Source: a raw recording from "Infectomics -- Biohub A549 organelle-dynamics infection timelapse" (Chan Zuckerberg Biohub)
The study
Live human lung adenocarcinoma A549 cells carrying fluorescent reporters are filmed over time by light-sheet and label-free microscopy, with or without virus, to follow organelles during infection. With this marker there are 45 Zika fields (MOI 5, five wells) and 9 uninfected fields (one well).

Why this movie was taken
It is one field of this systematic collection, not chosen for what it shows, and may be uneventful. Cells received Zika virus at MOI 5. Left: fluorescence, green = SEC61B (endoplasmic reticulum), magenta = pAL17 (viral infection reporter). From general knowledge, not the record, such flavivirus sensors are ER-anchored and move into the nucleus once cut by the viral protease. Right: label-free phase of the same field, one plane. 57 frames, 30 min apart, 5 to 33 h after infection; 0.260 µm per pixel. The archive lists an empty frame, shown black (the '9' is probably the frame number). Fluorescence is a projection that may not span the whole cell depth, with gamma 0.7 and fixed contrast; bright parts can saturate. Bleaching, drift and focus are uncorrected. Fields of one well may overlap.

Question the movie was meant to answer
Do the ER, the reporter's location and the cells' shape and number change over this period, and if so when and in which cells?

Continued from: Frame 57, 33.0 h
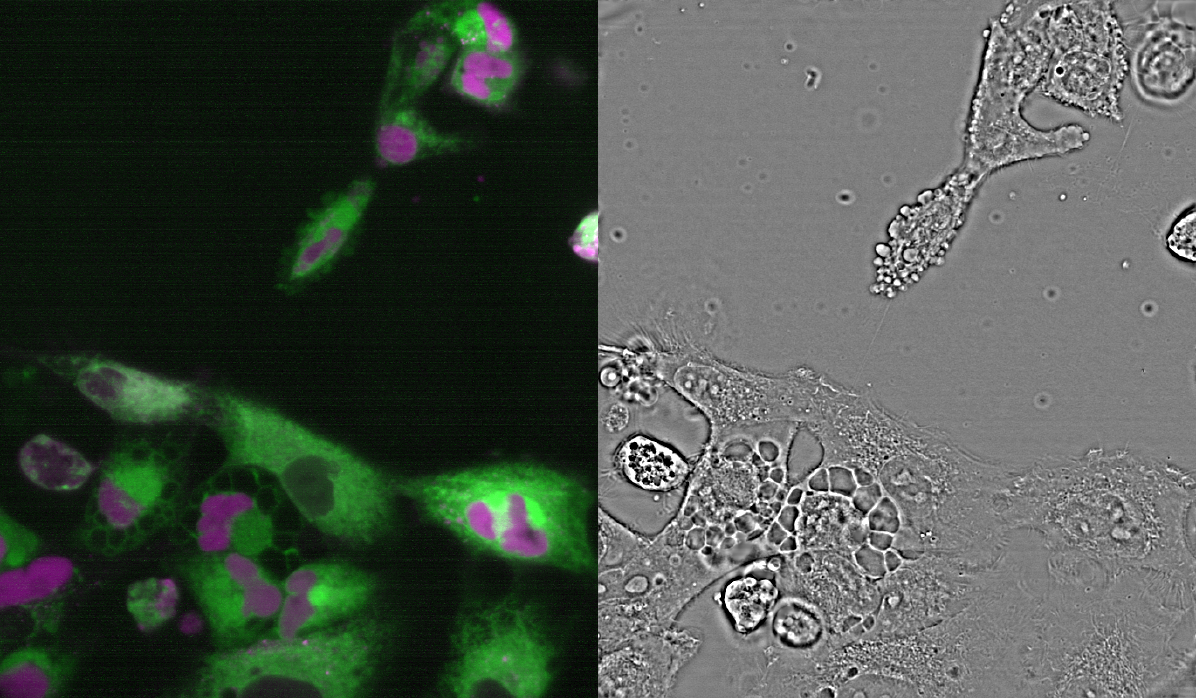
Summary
Zika virus makes its proteins at the ER. If pAL17 is a typical ER-anchored sensor, viral protease would release its reporter into the nucleus. At 5 h, four island nuclei already held dim reporter, as in uninfected cells. From about 8 h the reporter rose in two SEC61B-positive island cells, and from 12 h in the isolated cell's daughters, while the reporter-rich cells' nuclei dimmed. SEC61B foci appeared around 12 h, and by 15–20 h ER had packed into compact masses beside bent nuclei, matching Zika ER clusters that merge beside the nucleus in other work (PMC10754076). Other nuclei filled later: a mitotic pair from 18.5 h, and SEC61B-rich sheet cells from 20 h and about 26 h, each before its ER packed. Through 33 h, cells crawled, blebbed and reattached, and some divided (about 10, 14.5 and 26–27 h). Large SEC61B-lined vacuoles developed from 26.5 h in two island cells that survived to 33 h, while less vacuolated cells collapsed at 24 and 30.5–32 h. Asynchronous infection probably explains this progression.

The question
Largely answered. Reporter location, ER and shape all change, unevenly between cells. Onsets of nuclear reporter are visible at about 8, 12, 18.5, 20 and 26 h. The sheet's lower cell gives the fullest timing: nuclear reporter doubles from 20 to 23 h, dense ER gathers at 22.5–25 h, mitosis follows at 25.5–26.5 h, and packing returns in both daughters by 32 h. The right-hand sheet cell repeats the order: reporter rises fourfold from 25 to 33 h and ER packs from 28.5 h. The candidate's upper-right neighbour stays reporter-low with spread ER. Cell number changes through division, death and migration, so net growth or loss cannot be read. Three uninfected fields show nuclear reporter fading and, in the frames examined, no compact ER masses or vacuole rings, which supports Zika as the cause. They come from one well and may overlap, and no viral staining identifies the infected cells.

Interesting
1. ER packing may be reversible. The late converter's crescent disappears at mitosis and compact ER re-forms in both daughters. Mitosis may disperse viral ER compartments, or rounding may merely hide them. Moderately sure of the sequence, unsure of the mechanism. Test: three-dimensional imaging with dsRNA and NS3 staining, then correlative electron microscopy, before and after division.

2. Vacuolation and death seem separable, and sisters may share a fate. The two most vacuolated island cells survive to the end, while the daughters of the reporter-rich cell fill with reporter together from 18.5 h and die about 1.5 h apart, little vacuolated. Vacuolation could be tolerated or lead to a slower death. Fairly sure of the order, but few cells and the movie's end limit it. Test: longer imaging with caspase and membrane-integrity dyes, plus caspase inhibition, in infected and uninfected cells, pairing sisters.

3. Compact ER masses often sit in nuclear clefts. The masses may press on the nucleus, or fill clefts made by cytoskeletal forces; lobed nuclei also occur in uninfected fields, so only the smooth ER mass looks infection-linked. In other work, ER clusters moved to the nucleus without microtubules or actin (PMC10754076). The association is clear, causation is not. Test: image lamin, microtubules and viral replication markers, then perturb microtubules or actomyosin.

